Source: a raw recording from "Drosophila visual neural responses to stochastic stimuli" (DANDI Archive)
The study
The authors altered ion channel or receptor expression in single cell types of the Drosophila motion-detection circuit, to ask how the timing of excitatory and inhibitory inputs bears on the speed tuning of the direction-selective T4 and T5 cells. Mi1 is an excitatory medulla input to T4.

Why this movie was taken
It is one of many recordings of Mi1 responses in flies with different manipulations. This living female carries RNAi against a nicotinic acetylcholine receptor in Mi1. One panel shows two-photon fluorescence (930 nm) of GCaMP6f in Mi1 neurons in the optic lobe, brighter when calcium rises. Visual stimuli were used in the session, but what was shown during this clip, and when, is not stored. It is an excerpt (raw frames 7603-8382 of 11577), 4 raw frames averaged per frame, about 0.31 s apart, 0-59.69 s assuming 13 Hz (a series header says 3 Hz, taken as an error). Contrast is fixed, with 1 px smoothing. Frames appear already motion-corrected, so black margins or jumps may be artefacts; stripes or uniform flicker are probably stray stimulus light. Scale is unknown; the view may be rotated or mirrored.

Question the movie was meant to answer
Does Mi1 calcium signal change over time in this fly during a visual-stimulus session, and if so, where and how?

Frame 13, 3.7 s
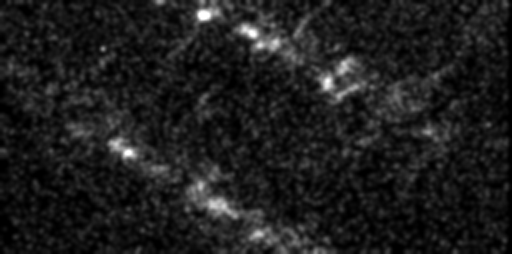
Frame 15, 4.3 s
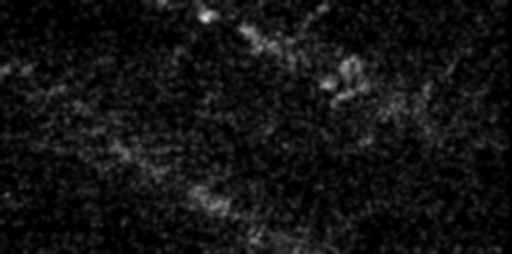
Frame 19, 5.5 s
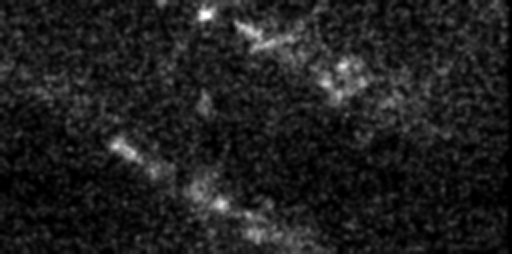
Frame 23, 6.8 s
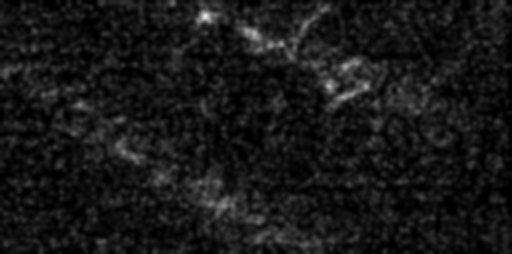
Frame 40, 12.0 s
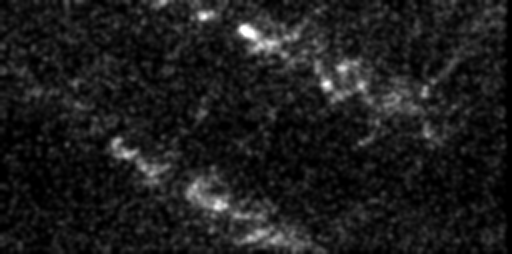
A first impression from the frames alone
The late part of each episode looks repeated: a dip, then the main shared peak 3–4 s after flicker returns, which suggests a frozen stimulus sequence. The notes treat the six episodes as separate bouts. Lined up, they share more than the ten-second alternation. Mi1 dips come near 4.3, 15.1–15.4, 24.9, 34.5, 44.3 and 54.8 s. Large shared peaks follow at about 5.8, 16.0, 25.5–25.8, 35.1–35.7, 45.5 and 55.4 s, again close to ten seconds apart. In the noted episodes the stray light is also lightest near 5.5, 15.7, 25.5 and 35.7 s, and dark soon after at 6.2–6.5, 16.9 and 36.0 s. Inference: the same brightness sequence may replay each time, and Mi1 follows it repeatably despite the receptor knockdown. If so, the episodes are repeat trials, and response reliability could be measured without a stimulus log. The early parts match less well: the large 14.5 s peak has no obvious partner in every episode. The match was made by eye after seeing the peaks.

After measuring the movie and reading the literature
Six flicker bouts, not one replayed light sequence
In this fly, calcium in Mi1 neurons peaked at about the same moment in all six flicker bouts, but stray screen light shows that none of the 15 pairs of bouts was the same whole light sequence, although one of the six bouts does reappear in recordings from three other flies.

Two tests the claim needs were unavailable: the stimulus log and the full recording. The test that could be run, comparing stray light between bouts, came out against it.

The calcium timing is real in this one clip. Mi1 arbors brighten during flicker bouts of about 6 s that return every 10 s, and in 6 of 6 bouts the largest peak in the analysed window falls 4.3-4.9 s after fitted onset (p=0.002). This is later than the stated 3-4 s, and the dips vary. Random sets of six bouts from other flies rarely align as well (p=0.006). None of the four other testable movies shows it.

Stray light tells whether the stimulus itself repeated. Two flies at the same raw frames agree in 6 of 6 bouts (r 0.88-0.96), and seven further cross-fly matches found by search give 0.74-0.85. In main, 0 of 15 whole-bout pairs match: 0.10-0.43, within the range of unmatched bouts (95% below 0.49). Half-frame displacement lowers matched bouts only to 0.56-0.94. The six bouts are therefore not repeats of one whole sequence and should not be pooled as repeat trials.

Several measurements go against a clean negative. Late halves of bouts 2 and 5 match at 0.89, above the unmatched maximum of 0.77, although that pair had a more generous search. Late halves of bouts 1, 3 and 4 reach 0.53-0.76. Late light is aligned somewhat more than chance (p 0.016-0.036). Light plus bout on/off predicts Mi1 at r 0.78 but leaves a positive late residual in five of six bouts. A partly shared late segment or a slow calcium build-up therefore remains possible; the cause of the alignment is untested.

The frozen-stimulus idea does hold between flies, in part. One of main's six bouts, the last, recurs in three other recordings (0.77-0.85). The remaining five have no convincing partner in the clips opened. A fixed pseudo-random script is my inference. Matched bouts do not yet show reliable Mi1 responses: arbor agreement for that bout was 0.84, 0.51 and -0.28.

Processing is an unlikely cause of the negative result, since matched bouts survive the same four-frame averaging, smoothing and fixed contrast. Averaging does blur fast light and limits late-half tests, and a one-minute excerpt cannot show repeats elsewhere in the session. Background was subtracted from the arbor signal, so leakage is unlikely to make the peaks; motion was not tracked separately.

The nearest paper opened, PMC13211874, already averages Mi1 noise responses over repeats. The source Methods could not be read. What remains is a technical use of stray light, not new biology.

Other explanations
1) One frozen sequence in every bout (the claim): about 2%. For: Mi1 alignment 6/6, p<=0.002. Against: 0 of 15 whole-bout light pairs match; maximum 0.43 versus >=0.74 exact or >=0.56 half-frame for matched bouts.
2) Some bouts share only a late segment: about 20%. For: late halves 2-5 at 0.89; 1-3-4 at 0.53-0.76 at zero lag in far pixels; light alignment p 0.016-0.036. Against: 1 of 15 late pairs exceeds the unmatched maximum, odd pairs were given two searches with smoothing whereas the null had one without, and pair 2-5 does not match over the whole bout (0.23). The row-resolved test could not help: it gave only 0.09 for a known match.
3) Slow Mi1 build-up within each bout, independent of the light sequence: about 15-20% as main cause. For: similarity falls from 0.41 to 0.24 on detrending; late residual positive in 5/6 bouts. Against: 0 of 4 other testable movies show the locking.
4) Light leakage or motion making the Mi1 peaks: under 5%. Background was subtracted, and far background correlates 0.17 with the arbor signal. Motion was not tracked separately; the record says frames appear already motion-corrected.
These are judgements and causes can overlap.

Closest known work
PMC13211874 (opened, passages) is nearest: GCaMP6f two-photon imaging of Mi1, full-field flashes, ternary noise filters, averaging when a noise epoch was shown twice. Same: cell, indicator, noise and averaging of repeats. Differs: C2 silencing rather than receptor RNAi, bar noise, stimulus known. Left as new: only using stray light to recognise shared bouts without a log, a technical point.
PMC8371135 (opened, passages): ternary noise for Tm9/T5 receptive fields. Same: noise mapping. Differs: OFF pathway, stimulus known.
PMC9474608 (source; could not be opened).

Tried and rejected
Stray-light autocorrelation near multiples of 10 s was weak (lags 32, 33, 65, 98, 130: 0.14, -0.06, 0.18, 0.05, 0.14). The first onset fit gave 9.84 s and misaligned late bouts. A +-4-frame lag search gave within-main values up to 0.58, but unmatched bouts of other flies reached 0.66 under the same search, so the narrower test of a check replaced it. Sliding windows produced many 0.7-0.87 maxima, judged unreliable because many spanned gray. Row-resolved matching lacked power (0.09 for a known match). Far pixels at zero lag were noisy (matched mean only 0.43); allowing +-1 frame and using more pixels improved this. My earlier statement that bout 5 differs throughout was wrong: its late half resembles bout 2. Full 11577-frame recordings were not available.

